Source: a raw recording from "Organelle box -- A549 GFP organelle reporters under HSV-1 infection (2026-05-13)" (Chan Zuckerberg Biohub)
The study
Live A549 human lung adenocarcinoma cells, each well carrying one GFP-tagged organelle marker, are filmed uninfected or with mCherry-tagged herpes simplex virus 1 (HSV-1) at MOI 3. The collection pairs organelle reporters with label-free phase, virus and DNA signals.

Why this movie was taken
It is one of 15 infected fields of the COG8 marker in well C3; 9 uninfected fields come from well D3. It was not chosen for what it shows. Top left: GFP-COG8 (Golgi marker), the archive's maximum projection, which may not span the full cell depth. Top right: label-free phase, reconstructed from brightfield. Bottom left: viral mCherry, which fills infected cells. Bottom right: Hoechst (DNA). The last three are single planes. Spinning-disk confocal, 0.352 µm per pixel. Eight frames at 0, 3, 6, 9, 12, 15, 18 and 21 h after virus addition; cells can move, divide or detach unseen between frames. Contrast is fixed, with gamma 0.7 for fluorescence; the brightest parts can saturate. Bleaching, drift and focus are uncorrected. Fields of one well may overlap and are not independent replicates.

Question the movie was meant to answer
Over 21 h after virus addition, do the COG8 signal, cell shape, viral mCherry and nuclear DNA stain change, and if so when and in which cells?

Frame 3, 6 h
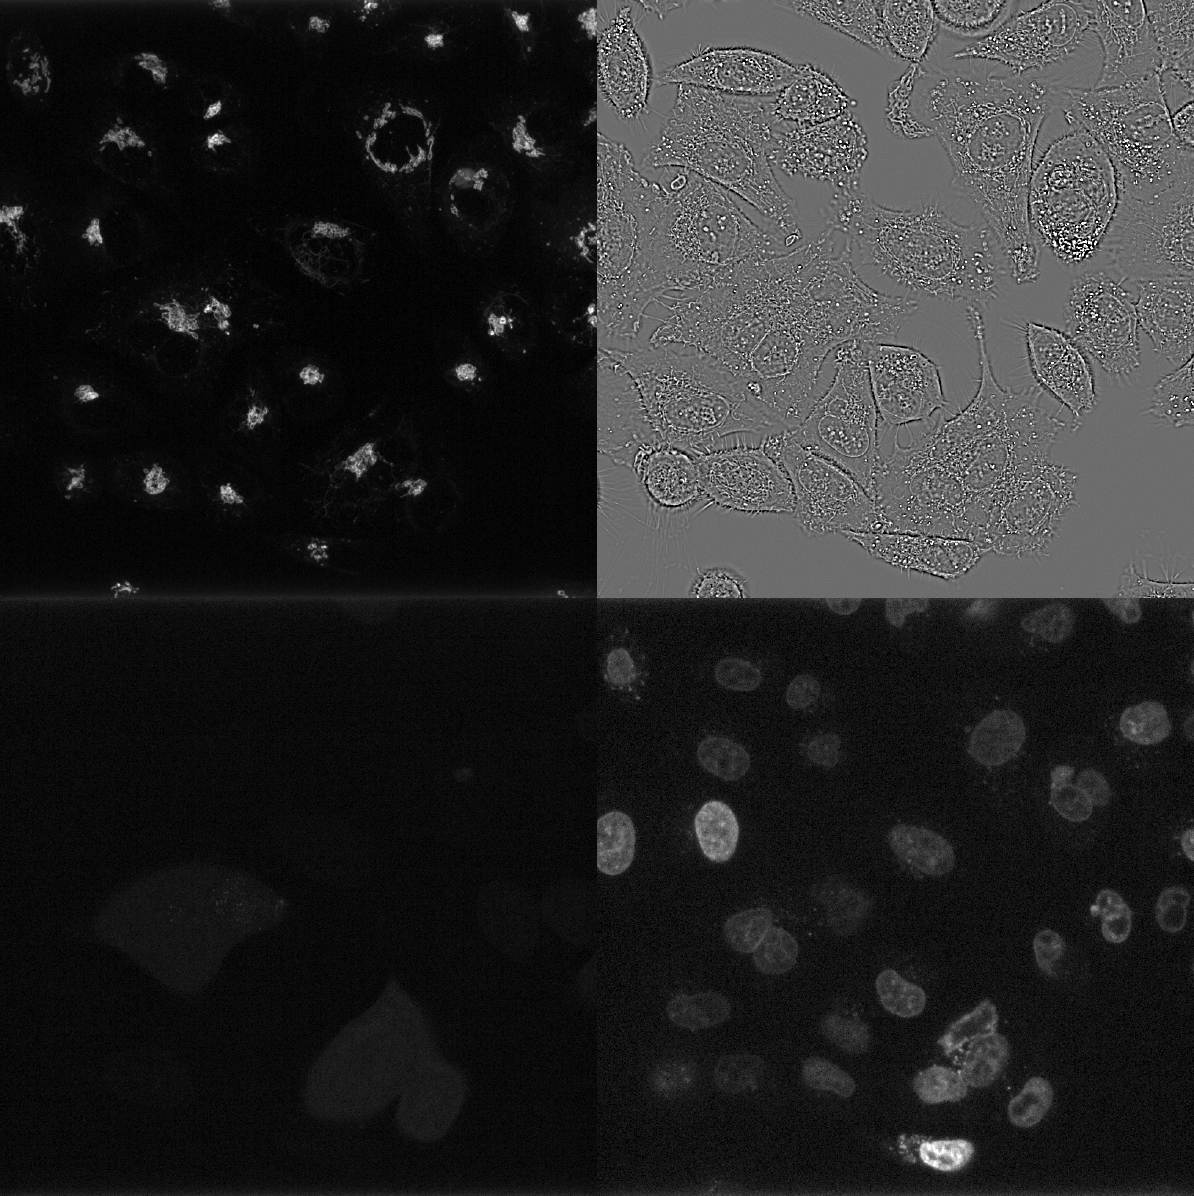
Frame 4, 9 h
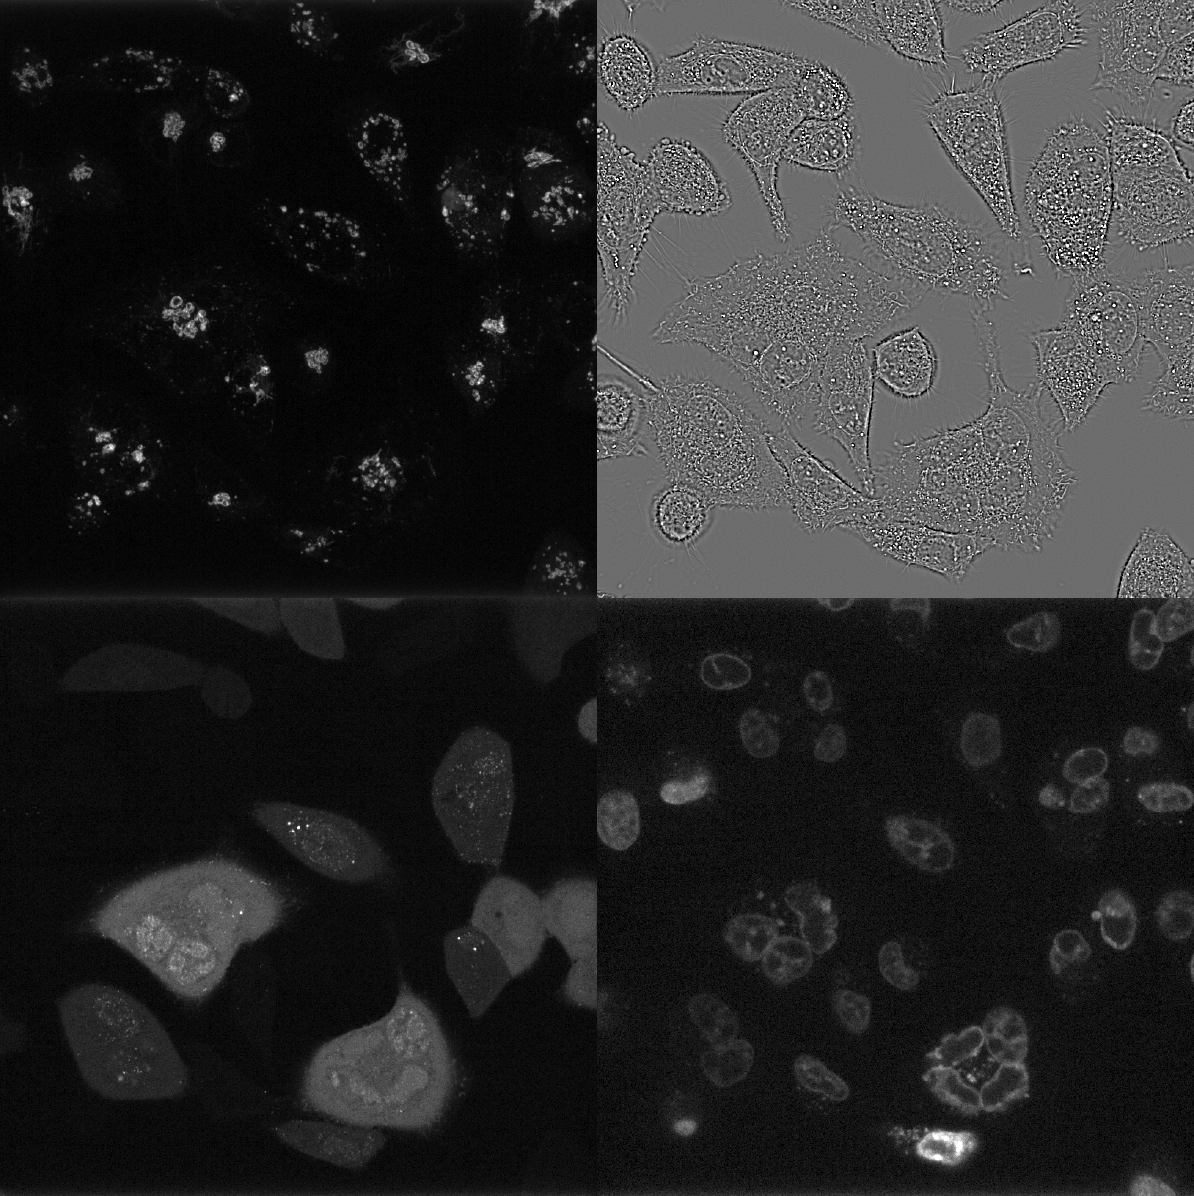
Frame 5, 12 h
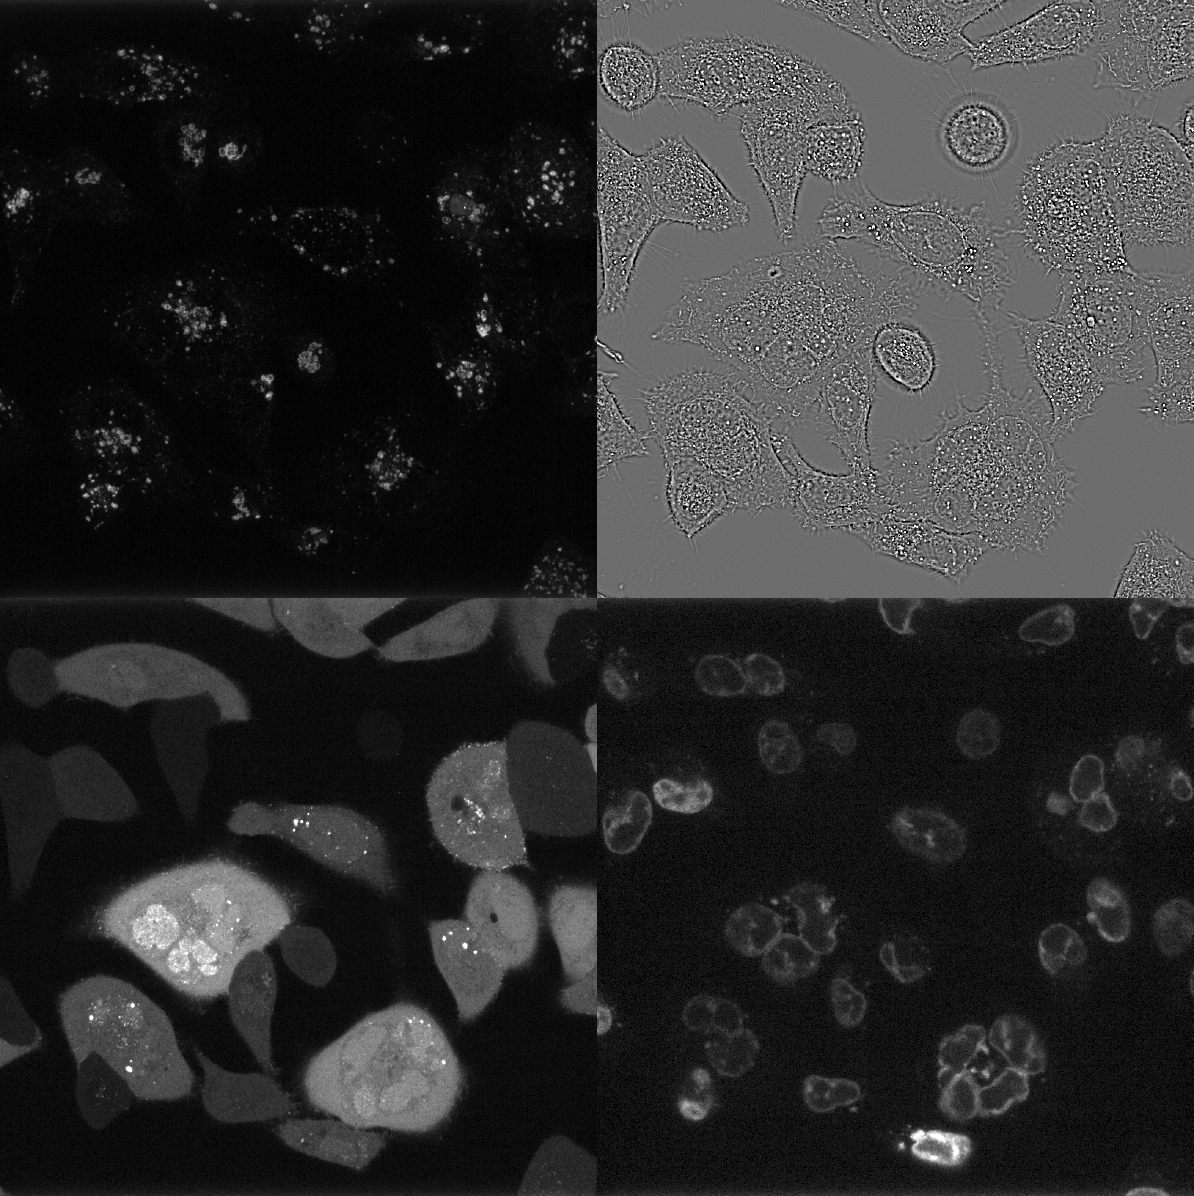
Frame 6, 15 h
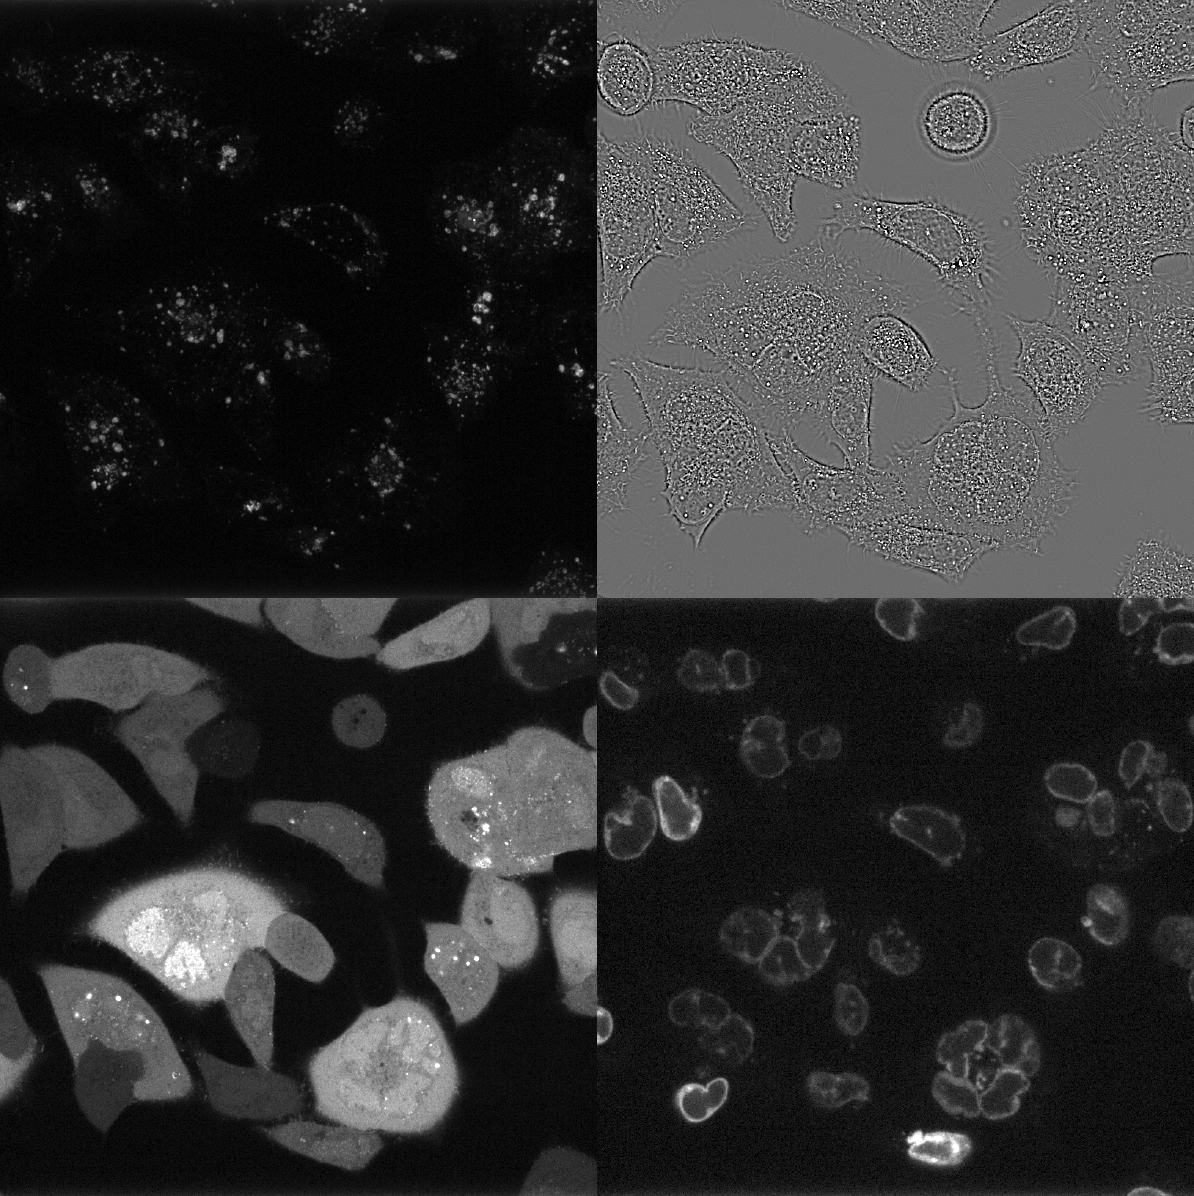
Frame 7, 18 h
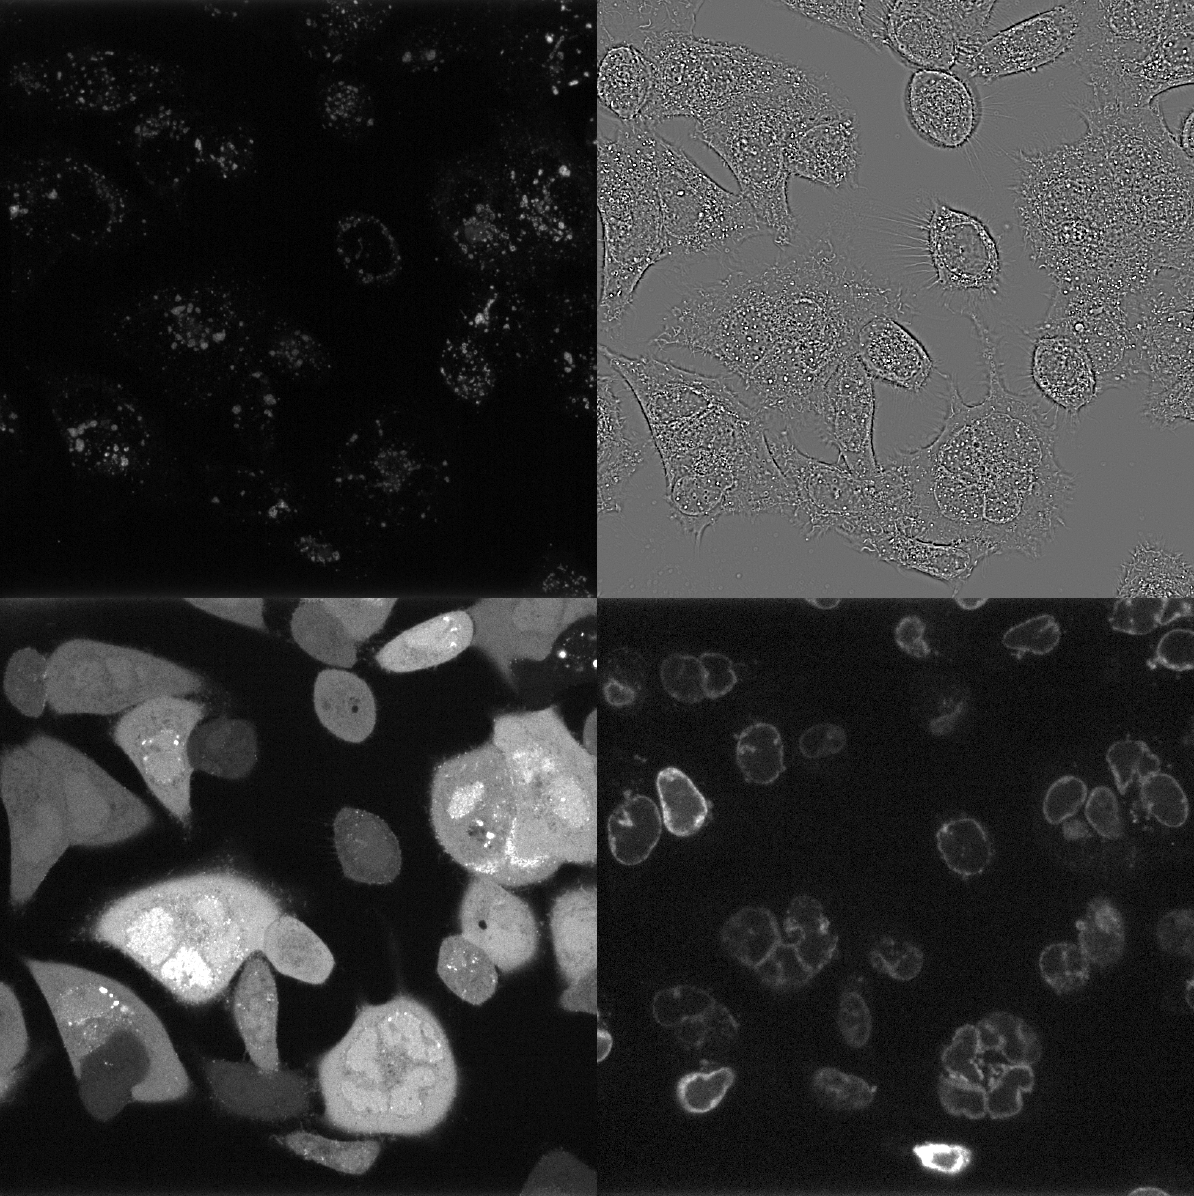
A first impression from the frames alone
Cell fusion seems confined to an early window; later bright–dim contacts do not fuse. Frames: the two multinucleate bodies are outlined at 6 h and essentially complete by 9 h. From 12 h the middle body touches a dimmer contracted cell at its tip, the lower-left bright cell wraps around a dim one, and the tapered cell touches a weak neighbour. Each contact keeps a sharp mCherry step to 21 h. Established: fusion needs gB, gD and gH/gL plus a gD receptor on the partner, and gD made in infected cells can block its own receptors. Inference: once most cells express gD, they may become resistant to fusion, so only the earliest infected cells meeting still-receptive neighbours form syncytia. Alternatives are that the early bodies came from cells already multinucleate or tightly overlapping, or that the contacts are apparent only.

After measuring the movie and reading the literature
Later cell mergers argue against an early-only window
In herpes-infected lung cells, 7 of 11 hand-picked cell contacts showed no lasting merger, but 4 of 11 appear to have merged after 9 hours, so fusion does not seem limited to the first hours; only one of these mergers is placed after 12 hours, and only probably.

The tests that would settle this could not be run: there is no membrane label, frames are 3 h apart, and contacts were picked by eye in 4 of 15 infected fields of one well. Fusion is therefore inferred and no rate is given.

The claim has two halves. The first, that large syncytia form early, holds for 2 of 2 bodies. In the lower one, separate nuclei, mostly with their own Golgi, are present at 3 h; its lobes share one mCherry level at 6 h and its nuclei form a ring by 9 h. Two nuclei of the middle body were already close at 0 h. Clustered nuclei occur in 2 of 2 uninfected fields, so prior multinucleation may contribute there.

The second half, that later contacts do not fuse, fits 7 of 11 measured contacts. The other 4 of 11, two of them in this same movie, appear to merge after 9 h with both partners already mCherry-positive. At the top left, two cells separated by a gap at 9 h are one two-nucleus body at 12 h, though the 12 h profile has a dip that could be a neck. In C_3_5, two compartments become one between 9 and 12 h, though the 9 h step is modest on one line and absent on another. Also in C_3_5, a small cell joins a giant one between 9 and 15 h; one 12 h line still shows a gap, another does not. At the left edge of the main field, a clear step at 12 h shrinks at 15 h and is nearly gone at 18-21 h (A/B 0.59, 0.79, 0.94, 0.97). This is the only event timed wholly after 12 h, and it is only probable.

Brightness can mislead: the main right pair is level at 15 h and shows a reversed step at 18 h. Could the data handling create the mergers? mCherry is a single plane, not a projection, but it was reduced in size, so a thin or tilted seam could be blurred away. Display gamma was undone. The Golgi evidence comes from a maximum projection and may superimpose cells.

The mechanism, resistance through gD, is untested by any channel here. The nearest paper opened, PMC5962101, already reports that a syncytial gB mutant favours uninfected neighbours and that drug-induced fusion has an early time limit, in Vero cells. The record says nothing about fusion.

Verdict: early bodies and stable contacts are real. A strict cut-off before 9 h is unlikely (about 15%); a cut-off near 12 h is less likely than not (30-35%).

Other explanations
1) Early-only window from gD/receptor interference (the reader's idea). For: 7 of 11 measured contacts show no lasting merger. Against: 4 of 11 appear to merge although both partners are already positive. gD, receptors and surface glycoproteins were not imaged, so the mechanism is untested. Strict cut-off before 9 h about 15%, before 12 h about 30-35%; a gradual decline about 25%, untested.

2) Pre-existing multinucleation. For: clustered or lobed nuclei in 2 of 2 uninfected fields, ring-like in D_3_1. Against, in the lower body: separate nuclei and mostly separate Golgi at 3 h. About 10% for the lower body, 30% as a contributor to the middle one.

3) Late mergers are brightness crossings, overlap or blurred seams. Crossing is shown in the main right pair and likely in the C_3_5 mid pair. About 35% for main left, 25% for C_3_5 low, 20% for main top left, 15% for the C_3_5 giant.

4) Non-fusing contacts are apparent only (layering, rounded or dying cells). Plausible for the tip and lower-left cells; not testable in one plane.

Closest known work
Nearest opened: PMC5962101 (passages). It states that cell fusion rarely occurs in HSV-1 infections, that the syncytial gB.A855V mutant "prefers to drive fusion with neighboring uninfected cells", and that salubrinal added by 4 h gave full fusion at 12 h, at 6 h half, at 8-10 h none. Same: timing and a preference for uninfected partners are already discussed. Different: Vero cells, drug or mutant driven, population assays. Left as new here: only individually followed contacts in A549, 4 of 11 apparently merging with both partners positive; too few and too selected to count as a finding.

PMC13556964 (review, passages): syncytium-forming HSV-1; no time window in the passages read.
PMC9600979 (passage): fusion assay started by adding receptor-bearing cells; receptor-negative targets give background fusion.
PMC8472851 (not opened; opening seen): review of HSV-1 fusion glycoproteins.

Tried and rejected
- Equal mCherry as sufficient sign of fusion: rejected, because the main right pair levels at 15 h and re-steps at 18 h.
- C_3_5 mid pair as a late fusion: rejected, a border remains.
- C_3_5 small/giant timed to 12-15 h: widened to 9-15 h, because one 12 h line has no gap.
- Misplaced ROIs: several C_3_5 low and right boxes fell on nuclei, on edges or off the cells and gave ratios against merger (low: 4.4 at 12 h, 2.7 at 15 h, 1.7 at 21 h; right: 1.42 at 15 h, 0.28 at 18 h, 0.61 at 21 h). Main-left boxes in a check gave 22 at 18 h (off-cell) and 1.61 at 21 h (box at the cell margin). All were replaced by line profiles or new boxes.
- C_3_7 (nuclei apart at 3 h, one body by 6-9 h) and C_3_2 (nuclei apart at 6 h, together at 9 h) look like early mergers, consistent with early fusion being common; not measured, so not in the 11.

